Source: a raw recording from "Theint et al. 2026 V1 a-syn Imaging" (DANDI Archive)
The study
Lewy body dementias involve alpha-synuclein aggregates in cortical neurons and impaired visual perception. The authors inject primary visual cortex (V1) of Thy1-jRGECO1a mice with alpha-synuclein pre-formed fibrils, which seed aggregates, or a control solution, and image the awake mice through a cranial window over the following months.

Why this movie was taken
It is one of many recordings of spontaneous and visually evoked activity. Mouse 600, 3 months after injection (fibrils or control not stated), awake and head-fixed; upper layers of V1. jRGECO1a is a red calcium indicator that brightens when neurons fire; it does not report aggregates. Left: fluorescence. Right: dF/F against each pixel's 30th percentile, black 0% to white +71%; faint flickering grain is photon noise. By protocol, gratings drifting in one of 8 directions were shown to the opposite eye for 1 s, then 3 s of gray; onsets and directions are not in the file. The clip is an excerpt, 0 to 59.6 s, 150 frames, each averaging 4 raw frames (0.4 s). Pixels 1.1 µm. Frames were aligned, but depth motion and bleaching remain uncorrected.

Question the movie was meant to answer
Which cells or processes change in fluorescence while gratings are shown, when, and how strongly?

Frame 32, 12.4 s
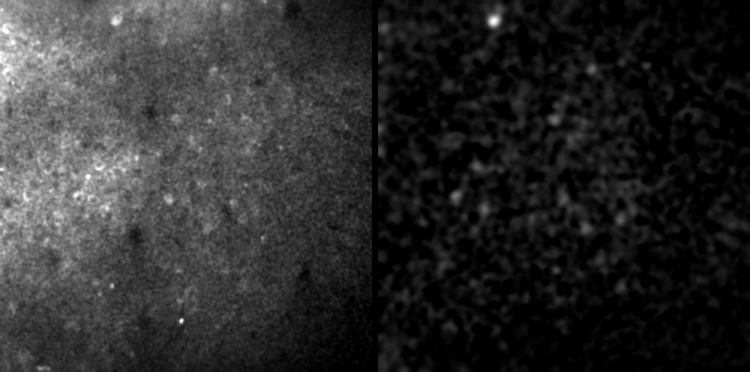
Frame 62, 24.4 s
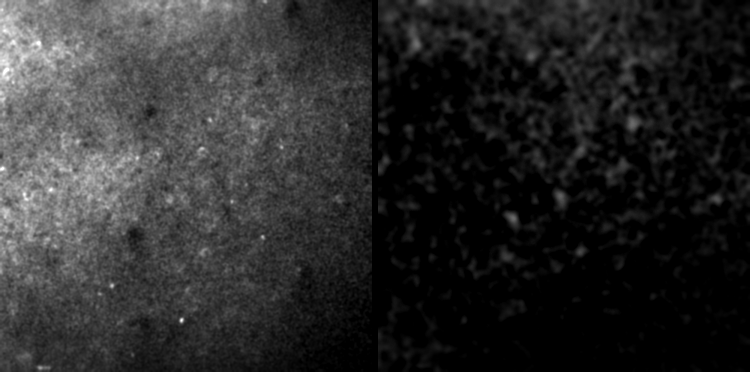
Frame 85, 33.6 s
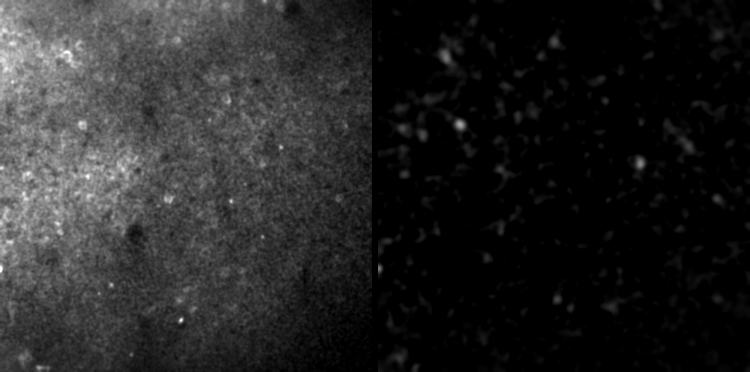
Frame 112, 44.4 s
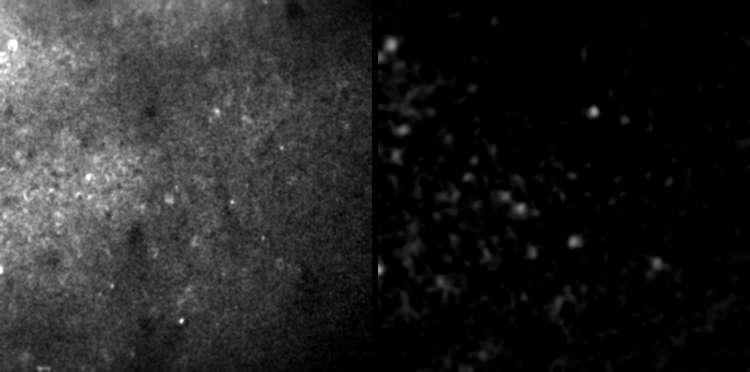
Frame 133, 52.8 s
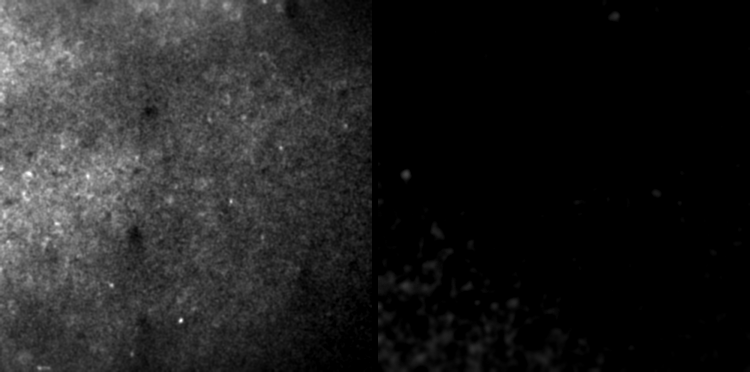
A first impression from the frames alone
A neighbouring neuron repeatedly lights up 0.4-0.8 s after the neuropil peak, as an offset or delayed responder would. Seen: a soma at what appears to be the same site is visible at 11.6, 23.6, 32.0, 35.6, 44.0, 56.0 and 59.6 s, each 0.4-0.8 s after a neuropil peak, and in several of these the neuropil is already dark. It is not evident in the sheet frames taken shortly before beats. Known: jRGECO1a loses most signal in one 0.4 s frame, so residual calcium from a peak-time burst is a poor explanation, at least for the 0.8 s cases. Inference: a grating-offset response, late recurrent drive or sustained firing. With the ring-like cell above it, two near neighbours may occupy complementary phases.

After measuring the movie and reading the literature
"Late" neuron mostly responds with the stimulus pulse
A nerve cell in mouse visual cortex that seemed to light up just after each grating-locked brightening is usually already bright during it and fades later than its surroundings, as a cell firing through the one-second stimulus would.

What cannot be tested comes first: grating times are not in the file and only one duration was used, so no lag from true onset or offset can be measured, and the cause of the tail is inferred.

The reader saw a soma below a ring-like cell glowing 0.4-0.8 s after several population pulses and suspected a neuron answering the end of the grating. The neuron is real: one compact site within about 2 px over 31 bright frames, more strongly locked to the 4 s cycle than any of 5000 shuffles, and present at all seven named times.

It is usually not late. Of 12 responding cycles (of 15), 10 are already above 3 sd in the field-peak frame. The mean is equal in the peak frame and the next (0.207, 0.201), then falls to 0.143 and 0.049. The sheets left out the seven peak frames; what they showed was mainly the fading soma against neuropil that had gone dark.

Against this, the maximum comes after the field peak in 6 of 12 responding cycles, the cross-correlation favours the 0.4 s bin, and the cycles at 16.4 s and 48.0 s cross only late. A prompt cell that stays on would do the first two; the last is unexplained.

I tested the alternatives. A drive lasting 0.8-1.2 s leaves 3-4% of the folded variance unexplained; one forced to start a second after the field leaves 72-89%. The soma starts 0.1 s after the field (5-95%: 0 to 0.25 s). Planted offset responses were recovered as late in 131 of 131 sites, so the test could have found one.

The reader rightly noted that jRGECO1a is fast: half-decay is 110-180 ms in Thy1 lines. The tail therefore suggests continued firing, one of the reader's own alternatives, and the grating lasts 1 s. The tail is long but not exceptional: equal sixth of 30 prompt cells across four grating movies. Two black-screen movies have almost no locked sites (4 of 285, 0 of 266).

Averaging four raw frames into 0.4 s blurs the onset, but simulated offset bursts stayed absent from the field-peak frame or small there for most bin alignments; an early one could reach it. The excerpt gives only 15 cycles. In-frame alignment does not correct depth motion, and screen light or haze may add to the field signal.

The ring cell's opposite phase is not established (r=-0.17, null sd 0.15). The source paper was not accessible. The nearest opened paper, PMC6181368, shows ordinary grating responses with this indicator in V1; nothing is left as new. Injection group is unknown, so this says nothing about synuclein.

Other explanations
Pure grating-offset response (about 3%): rejected in the mean. It survives only if the whole field rise is itself an offset response.
Prompt response plus late recurrent drive or variable latency (about 10%): fits 31.6-32.0 s and 16.4 s; not separable at 0.4 s.
Slow calcium decay, including from synuclein (about 4%): tail and firing duration trade off with tau. The cell's tail (0.67 of peak at +0.8 s) is in the long group, equal sixth of 30 prompt cells in four grating movies, but not beyond it. Group and pathology are unknown.
Several cells: centroid sd under 2 px argues against. Neuropil bleed, light leak or motion as the soma signal: a compact fixed spot survives local subtraction. Light leak or haze in the field timing signal is not excluded (additive intercept about 7 raw units; vessels also brighten).

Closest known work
Nearest, PMC6181368 (opened at passages): Thy1-jRGECO1a V1 cells responding to 8-direction drifting gratings, half-decay 110-180 ms by line. Same indicator line family, region and stimulus class; differs in 29 Hz sampling and known stimulus times. Nothing is left as new beyond one more example.
PMC4846379 (opened at passages): viral jRGECO1a in V1, half-decay 390 ms after stimulus end; a similar tail, different delivery.
PMC10849505 (opened at passages): L2/3 V1 cells differ in time of peak activity; different stimuli and training.
PMC8643497 (opened at passages): seeded synuclein cortex with unaltered transient kinetics; different injection site and indicator.
PMC4537103 (abstract opening only): rebound depolarization work in mouse V1, a lead for offset mechanisms; not tested here.

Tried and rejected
Complementary phase with the ring-like cell: correlation -0.17 against a shift-null sd of 0.15; the ring cell is more weakly locked (p=0.012) and mostly silent before 29 s, then does favour mid-gray phases. Not established.
A later spot, x=245, y=119 (0.01 at peak, 0.12 at +0.4 s): onset 3.45 s, 22% unexplained; still not 1 s late. Correction: my first report swapped its coordinates, and the 'late cell' column in a check used the wrong spot; a check replaces it.
By-product: population response patterns correlate at a lag of 8 cycles in 4 of 4 grating movies (main 0.11 or 0.22 by definition used; others 0.05, 0.29, 0.20; permutation p≤0.0012) and in 0 of 2 black-screen movies. This suggests a repeating order of directions, which is protocol. For the target cell alone it is not significant (r=0.59, p=0.088).
Caveat: the 6-month black-screen movie has excess field power at 0.25 Hz (12.8x) but no locked site, so field power alone is not a stimulus marker.

